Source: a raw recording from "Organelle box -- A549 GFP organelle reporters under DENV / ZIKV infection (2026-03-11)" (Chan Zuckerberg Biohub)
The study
Live A549 human lung adenocarcinoma cells, each well carrying one GFP-tagged organelle marker, were imaged in 3D every 6 h on a spinning-disk confocal in two uninfected wells, a Dengue-virus well and a Zika-virus well.

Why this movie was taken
It is one of 9 fields of the Zika well (D1) filmed with this marker; Dengue (C1, 9 fields) and uninfected (A1, B1, 18 fields) wells share its layout and fixed contrast. It was not chosen for what it shows and may be uneventful. Left: GFP-tagged MAP1LC3B, an autophagosome marker, as a maximum projection that may not span the cells' whole depth (gamma 0.7; brightest parts can saturate). Right: label-free phase, one plane, same field. 0.353 µm per pixel. Four frames, at 0, 6, 12 and 18 h after the first; filming began a few hours after virus was added, dose not given. No channel reports which cells are infected. Cells can move, divide or detach unseen between frames. Bleaching, drift and focus are uncorrected. Fields of one well may overlap and are not independent replicates.

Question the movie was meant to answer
Do the distribution and brightness of the MAP1LC3B signal, and the cells' shape and number, change over 18 h in the Zika-virus well, and if so, how?

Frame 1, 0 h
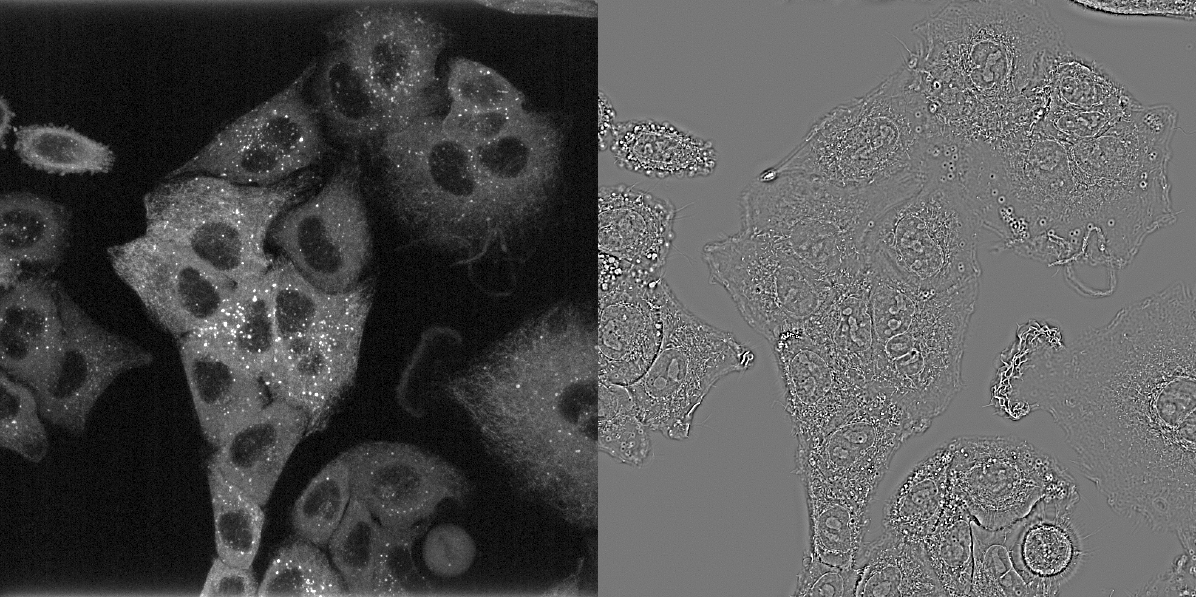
These A549 cells, a lung adenocarcinoma line, grow as flat epithelial islands and carry GFP-tagged MAP1LC3B (LC3B). From other work, LC3B is mostly soluble until autophagy couples it to lipid on growing autophagosome membranes, turning diffuse signal into puncta. Fusion with lysosomes then degrades the cargo, and acid dims GFP, so puncta reflect the balance between formation and clearance rather than flux. Zika virus remodels the ER for replication and uses LC3, partly through noncanonical routes [PMC6334974]; the experiment asks whether LC3B and cell shape shift as infection could progress.

At this first time point most cells are spread, with intact edges and a diffuse cytoplasmic LC3B pool around darker nuclei. Autophagic load already varies: the central cells hold many large, bright puncta near their nuclei, while the top and upper-left cells hold a moderate number and others few. Overall reporter level also varies, probably from uneven expression. Fine fibrous texture in the flat cells may be LC3B along microtubules, to which it can bind [PMC2843706]. One smooth round cell is probably in mitosis: it stays anchored by radiating retraction fibres, has almost no puncta, and shows a faint LC3B-poor band about 10 µm long, as a chromosome plate would leave. Autophagosome formation is repressed in mitosis in other cells [PMC7138195]. A small spiky cell looks contracted. Zika cannot be assigned as the cause of any of this, because no infection marker exists, filming began after virus was added, and basal autophagy alone gives puncta.

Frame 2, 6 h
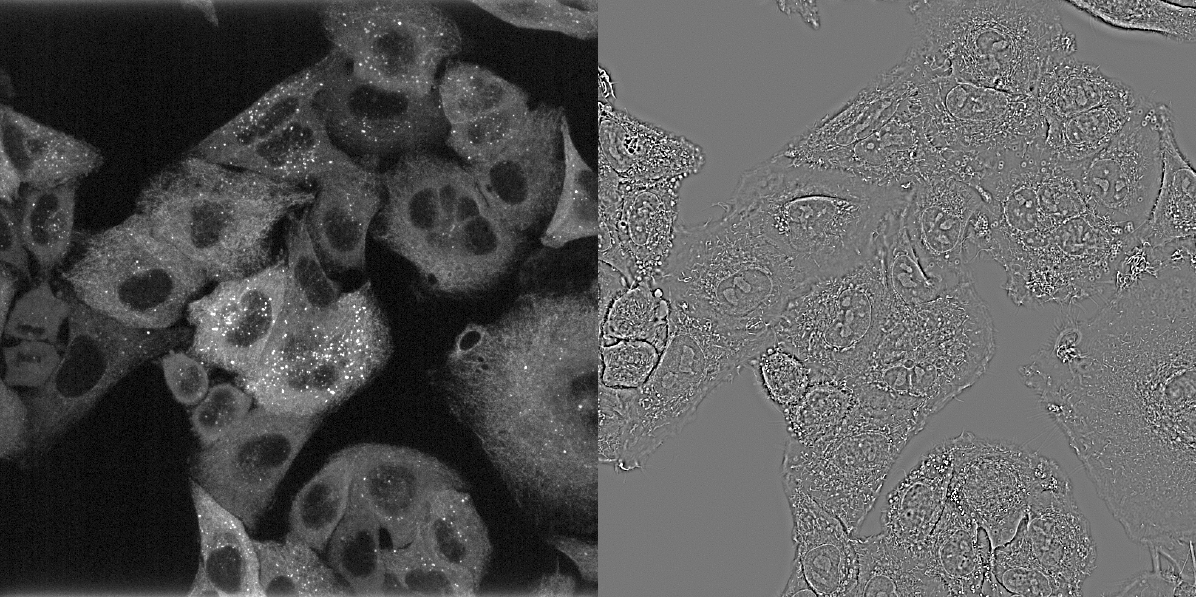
The island keeps remodelling and dividing, with no field-wide rise in autophagic load. Cells now cover about three-fifths of the field rather than half, while their typical LC3B brightness is little changed and bright puncta per cell area are, if anything, about a third fewer. The large LC3B puncta remain concentrated in the brightest central cells; the upper-left edge cell shows somewhat more, the top cell about the same. Autophagosome load still differs cell by cell rather than rising together.

On the left, two apposed, sharply outlined cells exclude LC3B from bar-like central zones, probably condensed chromosomes late in division. The two small rounded cells below the central group may be recent daughters. The smooth round cell of 0 h is gone and flat, nucleated cytoplasm occupies its place, which favours mitosis and re-spreading over death, though detachment is possible.

The giant cell's edge now forms an LC3B-rich ring around a mostly clear space about 7 by 5 µm, with a refractile clump against its lower rim, where curled debris lay nearby before. It could be a large vacuole, a cup folding around fluid or debris, or a gap in the sheet-like edge. In the large cell above it, the trailing fibres have been drawn in and several nucleus-like dark compartments cluster together. At 0 h only two round nuclei lay in this area, and one similar nucleus now sits in a separate cell alongside, so the segmentation is probably new: an abnormal division, or possibly vacuoles. None of this identifies infection.

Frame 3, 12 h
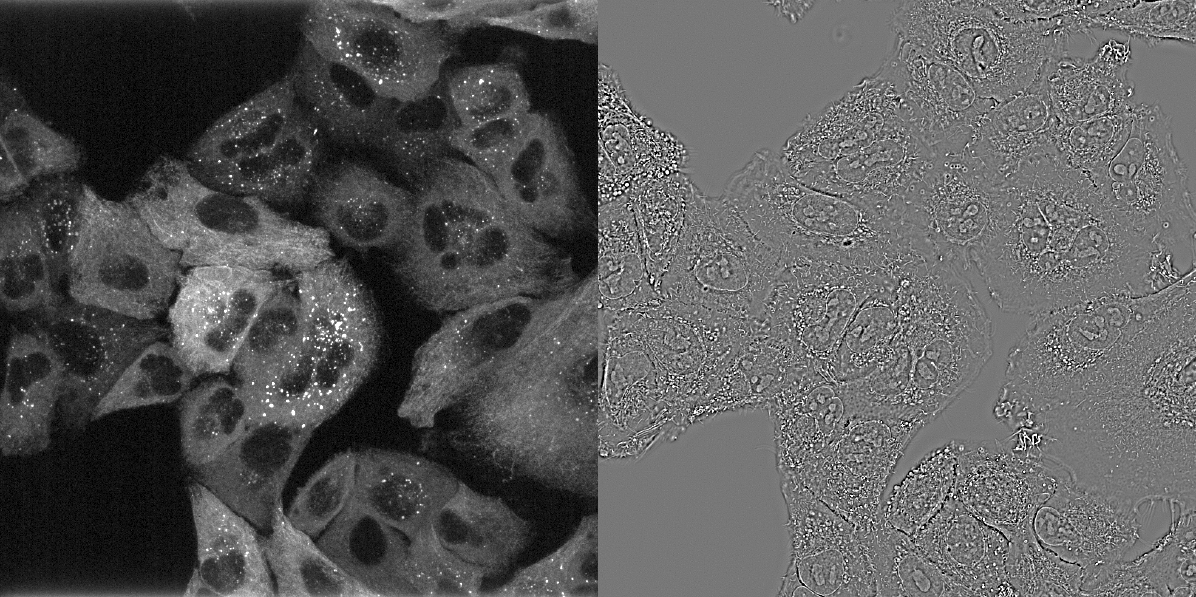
Autophagosome load rises in a few cells, while the strong cell-to-cell differences persist. The right central cell changes most: its total puncta signal is about half again that of 6 h, its large puncta are more numerous, and they crowd within a few micrometres of its lobed nuclei. The top cell's puncta brighten without moving inward, since they were perinuclear from the start, and the cell with several dark compartments regains small puncta. Across the field, bright puncta per cell area only return toward their 0 h level. Autophagosomes generally travel inward along microtubules toward lysosomes, so this may be more formation, slower clearance or simple gathering.

That multi-compartment cell shows separate nuclei in phase plus a small round dark body, favouring multinucleation, perhaps with a micronucleus. Lobed or indented nuclei are clear in several cells, including the two that have spread from the small rounded pair. Zika gathers ER membranes around the nucleus [PMC10766649] and might deform it, but multiple and lobed nuclei also occur in the uninfected wells of this experiment.

The mitotic figures on the left are gone, and the small rounded cells have spread, supporting recent division. A nucleated cell now fronts the giant cell. The LC3B ring has vanished, while refractile clumps still lie along that edge, so completed engulfment looks less likely. No widespread rounding or loss is evident.

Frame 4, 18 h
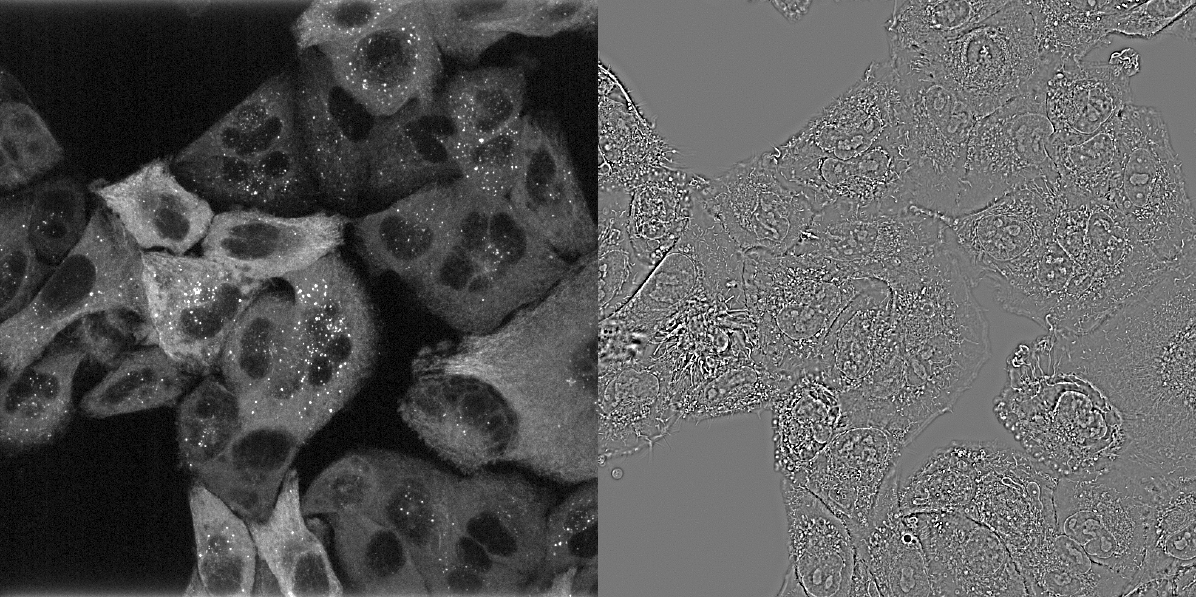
LC3B still shows no field-wide shift at 18 h, and the local rise of 12 h has partly reversed. In the right central cell, puncta are about half as many and generally smaller, though those left still lie close to the nuclei, and its diffuse pool is dimmer too. This could reflect clearance, fewer new autophagosomes or focus. The bright neighbour and most of the top cell's load persist, and the upper-left edge cell has lost about half of its puncta signal.

Two compact cells, with matching strong, mostly diffuse LC3B, now lie where one broad cell spread. They are probably its daughters, since reporter level is inherited: they match the broad cell's brightness and are clearly brighter than the flat cell that lay beside it. The division itself went unseen.

Stress is local. Between the left cells, the dim cell of 12 h has lost its clear oval nucleus and become irregular, with dark gaps in LC3B and a burst of spiky fibres in phase, probably a cell retracting or dying. The cell fronting the giant cell has pulled in its leading edge and thickened, with threads running to the clump. Where it had one oval nucleus, LC3B-bright strands now divide a large dark area into several chambers, either a segmented nucleus or vacuoles around a folded one. A small cell below the central group has also become compact and coarsely textured in phase. Each could be detaching, stressed or preparing to divide. Most cells stay spread, so no widespread cytopathic effect is visible, and these isolated changes cannot be attributed to Zika.

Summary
LC3B is mostly soluble until autophagy lipidates it onto autophagosome membranes, where it forms puncta; lysosomal fusion then clears cargo and acid dims GFP, so puncta report a balance, not flux. Throughout, A549 cells kept a diffuse LC3B pool, with puncta loads differing sharply between neighbours. At 0 h, large puncta crowded the central cells and one round, nearly puncta-free cell was probably in mitosis. By 6 h, the central cells remained the strongest, while paired cells with bar-like LC3B-free zones suggested late division. At 12 h, the right central cell held more and larger puncta close to its nuclei, and the top cell's brightened in place, consistent with increased formation, slower clearance or inward transport. By 18 h, the right central cell had lost about half its puncta, the rest staying near the nuclei. The island kept rearranging: small rounded cells spread between 6 and 12 h, and two compact, matching cells at 18 h were probably daughters. At 18 h, one left-hand cell was retracting or dying and two others, one beside the giant cell, had contracted, but most cells stayed spread.

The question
Partly. LC3B changed within individual cells, with a local rise at 12 h that had partly reversed at 18 h, but there was no sustained shift across the field: typical cell brightness stayed within about 12% of its start, and bright puncta per cell area dipped at 6 h and never exceeded the 0 h level. Cell shape changed through migration, division and local contraction; cell cover rose from about half to two-thirds of the field, through division, entry, spreading or all three, with no widespread rounding or loss. The 0 and 18 h frames show this best. Uninfected wells show the same uneven puncta, fibrous LC3B, rounded mitotic cells and lobed or multiple nuclei, so none of these marks infection. Bright puncta per cell area rose in two other Zika fields sampled, and fell by about half in two of three uninfected fields, rising in the third; this field fell slightly. That is too few fields for a conclusion. The movie cannot say whether Zika caused or failed to cause anything: infected cells are unmarked, infection may be sparse or early, and six-hour gaps hide turnover. Counting all fields of every well, with an infection stain, is needed.

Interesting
1. LC3B level and puncta load separate. The two compact cells at 18 h are bright but mostly diffuse, as their probable mother was at 12 h, while the right central cell carries many puncta despite a dimmer pool. Autophagic state, not reporter dose alone, probably sets puncta number (moderate confidence), though LC3 can also collect on p62 aggregates [PMC6625982]. Bafilomycin treatment, endogenous LC3B and p62 staining and a lysosome marker would separate formation, clearance and aggregation.

2. One upper-right cell appears to keep several nuclei from 6 to 18 h, with a small extra body at 12 h, where only two round nuclei were seen at 0 h. Abnormal division, failed cytokinesis or fusion could explain this (multinucleation fairly likely, micronucleus uncertain, viral cause unsupported, since uninfected cells show similar nuclei). DNA and membrane labels with frequent imaging would show its origin; counts across wells would test infection.

3. The giant cell's edge formed an LC3B-rich ring around a mostly clear space at 6 h, with a refractile clump against its rim, gone by 12 h. This could be a large vacuole or attempted engulfment with LC3 conjugated to a single membrane, or merely cytoplasm folded around a gap (low confidence). Fast 3D imaging with a membrane dye and ATG16L1 mutants would distinguish them.

